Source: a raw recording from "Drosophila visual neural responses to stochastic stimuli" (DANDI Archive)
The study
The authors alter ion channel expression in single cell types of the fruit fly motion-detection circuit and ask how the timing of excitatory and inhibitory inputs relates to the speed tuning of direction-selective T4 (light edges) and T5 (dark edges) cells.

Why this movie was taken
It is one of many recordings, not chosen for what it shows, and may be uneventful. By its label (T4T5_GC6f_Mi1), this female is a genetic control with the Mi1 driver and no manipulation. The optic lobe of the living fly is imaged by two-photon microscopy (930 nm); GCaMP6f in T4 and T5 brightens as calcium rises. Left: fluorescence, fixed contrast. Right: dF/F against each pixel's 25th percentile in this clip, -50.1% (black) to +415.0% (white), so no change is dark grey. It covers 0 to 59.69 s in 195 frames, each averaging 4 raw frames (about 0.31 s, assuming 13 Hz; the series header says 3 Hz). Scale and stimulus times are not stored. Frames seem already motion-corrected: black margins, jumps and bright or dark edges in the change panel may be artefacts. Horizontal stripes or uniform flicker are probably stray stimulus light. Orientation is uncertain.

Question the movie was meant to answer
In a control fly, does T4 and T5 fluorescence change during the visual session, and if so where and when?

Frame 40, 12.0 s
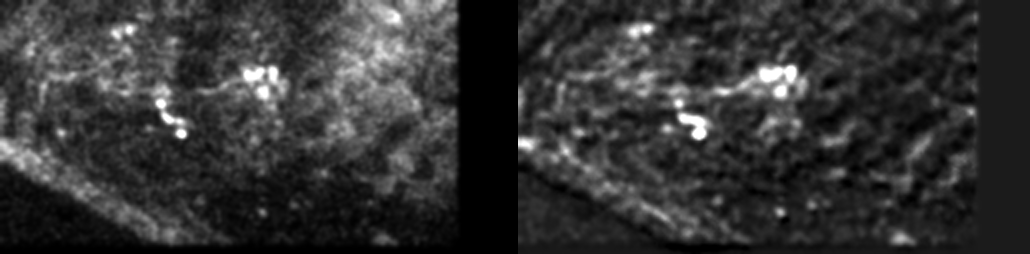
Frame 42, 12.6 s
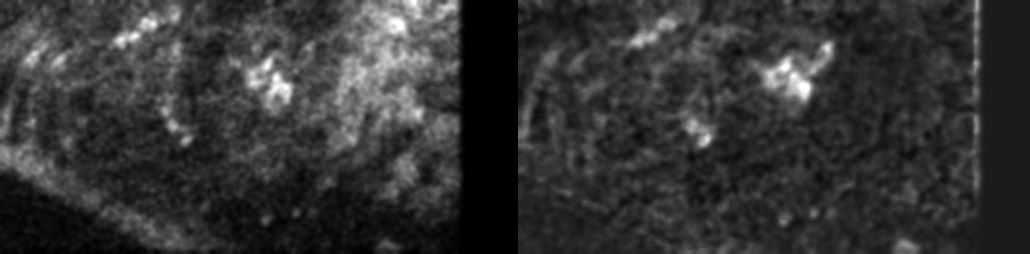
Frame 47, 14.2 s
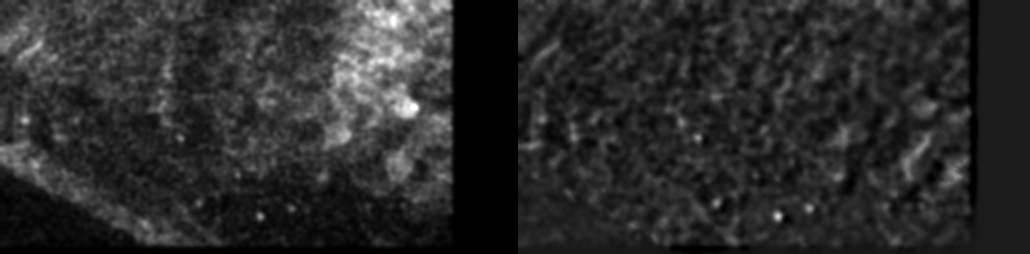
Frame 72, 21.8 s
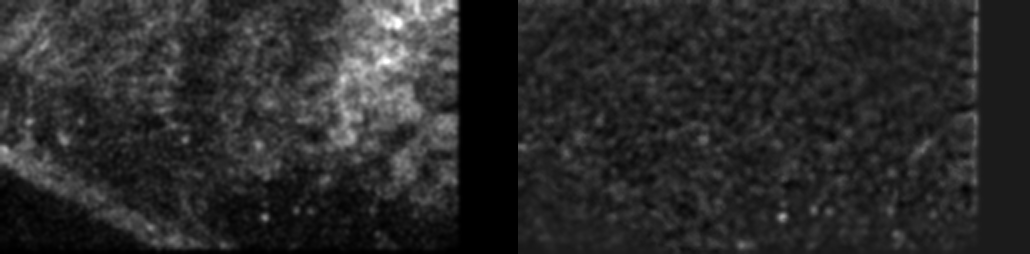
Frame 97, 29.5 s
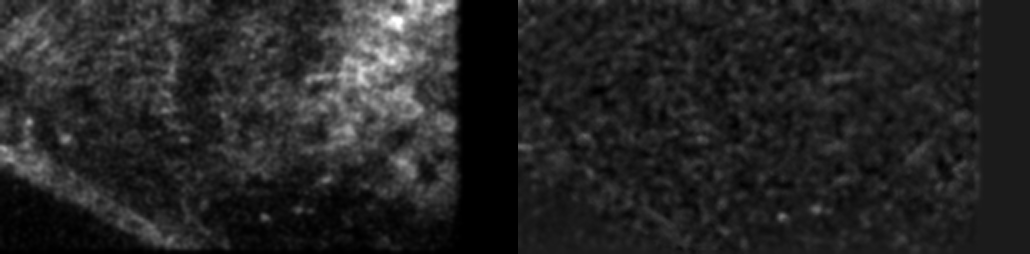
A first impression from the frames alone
The same boutons seem to fire in two brightening sweeps whose recruitment orders are opposite. Seen: the four-part bead arrangement at 34.8-35.7 s (three beads in an oblique row plus a satellite bead on the band side) closely matches the one at 12.0 s. It is displaced only slightly, and roughly together. Both times it nears the top of the dF/F range. Yet activity passes away from the dim region in response one and toward it in response three. It does not light up in the shown frames of the darkening responses. Known: a T4 axon terminal should respond far more strongly to one direction than to its opposite. Inference: there are three options. These cells may be weakly selective along this axis, for example because the edge also has an orthogonal component. Two opponent cells may have interleaved boutons that this resolution cannot separate. Or recruitment order may not report stimulus direction. The notes treat each response separately and do not compare bead identity.

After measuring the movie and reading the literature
Same fly nerve endings answer both sweep directions
In one fly, the same string of four nerve-ending swellings lit up during two bright-edge responses that crossed the tissue in opposite orders, as did about half of the responding spots in that movie, so weak direction preference there was not unique to this string.

What cannot be tested comes first. Stimulus directions are not stored, each sweep order occurs once for this chain, and the clip holds no usable orthogonal edge. The claim is therefore about 1 chain in 1 fly over 2 passes.

T4 cells report moving light edges, and a terminal should answer one direction far more than its opposite. Here 4 of 4 beads of a short chain return in a second light sweep within one pixel of their first peaks; the patches correlate at 0.88, against at most 0.51 elsewhere. Sub-pixel centroids agree to 0.6 px for the three main beads. The satellite moves 1.3 px, so it may be partly another source. The chain is silent, or nearly so, in both dark sweeps. It is T4-like by inference.

The orders are reversed: activity climbs the image in sweep 1 and descends in sweep 3. For 36 spots active in both, the two times sum to 154 frames with SD 1.07, tighter than all 5000 shuffles. The slope is -0.73 to -0.88, not exactly -1, and a single plane cannot prove 180 degrees.

The strength match is softer than it looks. Main beads are clipped; unclipped flanks favour sweep 3 by 1.37-fold and the satellite by 5.6 against 2.0.

Nor is the chain exceptional. In this movie 27 of 74 spots have an index below 0.2 and only 15 of 74 exceed 0.5. A cluster near y 85 repeats at 0.89, and dark-edge spots are shared too. Among five other movies, one control shows a shared bead column, one is mixed, and three are mainly selective, up to 55 of 60 spots above 0.5 in rec_15982882. The method can therefore see selectivity; this fly or plane simply shows less of it.

Averaging four raw frames and smoothing could merge neighbouring terminals, but could not put beads back at the same places 23 s later.

The nearest paper opened reports mean selectivity of about 0.8 with edges. Another finds single terminals tuned to diagonals, so an off-axis terminal answering both edges is expected.

Conclusion: the beads match and the orders are opposite (seen). Modest selectivity along this axis, perhaps from off-axis tuning, is the best reading (about 50%), with interleaved terminals next (about 27%). Cause and mechanism are untested.

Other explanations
(1) Opponent or adjacent-layer terminals interleaved below resolution, about 27%. For: satellite shift and bias, sweep-3-only beads nearby, a neurite passing the top bead in sweep 1. Against: three main beads recur to 0.6 px.
(2) The edges were not 180 degrees apart, about 13%. For: one-dimensional readout, slope not exactly -1. Against: time sum tighter than all 5000 shuffles.
(3) Indicator or display saturation, or out-of-focus mixing in this plane, making selective terminals look alike, about 8%. For: main beads clipped, and half of all spots look weakly selective. Against: flanks differ only 1.37-fold.
(4) Drift, splice or projection artefact, about 2%. The movie averages 4 raw frames and smooths by 1 px; this can blur timing and merge adjacent terminals (it feeds rival 1) but cannot place four beads at the same spots 23 s apart. The change panel was not used for identity. No identical consecutive frames.

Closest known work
Nearest, PMC5582866 (Haag 2017, passages read): T4/T5 in all four layers, ON and OFF edges, mean (PD-ND)/(PD+ND) about 0.8. Same: cells, edges. Differs: layer means, no single weakly selective bead chain.
PMC8769539 (Henning 2022, passages read): single terminals spread over six diagonal tunings plus a noise class; supplies the off-axis reason.
PMC5047565 (Yue 2016, passages read): regions for a 45-degree diagonal overlap its two component cardinals (35-48%) and rarely the other two cardinals (3-6%). It does not test opposite pairs of cardinals directly.
PMC13211874 (C2/C3, passages read): null-direction responses rise when feedback inhibition is blocked; here the fly is a control.
Left as new: only one documented example in one clip, of a kind these papers already allow.

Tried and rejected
My earlier wording that neighbours answered mainly one sweep was wrong and is withdrawn: 15 of 74 spots exceed index 0.5 and 27 of 74 fall below 0.2. "Whole-neuropil bidirectionality rejected" is narrowed: the patch at y 30-58 separates the sweeps (0.06-0.13), but the patch near y 85 does not (0.89). Hot-pixel overlap in the main movie is 0.38 against a shifted-map mean of 0.09, maximum 0.23, so sharing exceeds crowding. Overlap was 0.54 in rec_15983302 and 0.15, 0.0, 0.03, 0.0 in the others. Time-sum in rec_15983302 (SD 1.04) is not clearly tighter than shuffles (mean 1.45, minimum 0.49). Sweep 5 was dropped as a repeat of sweep 1: the clip ends too early and its left-region pattern differs (0.11). Bead-by-bead reversal inside the chain was not found. No layer was assigned.

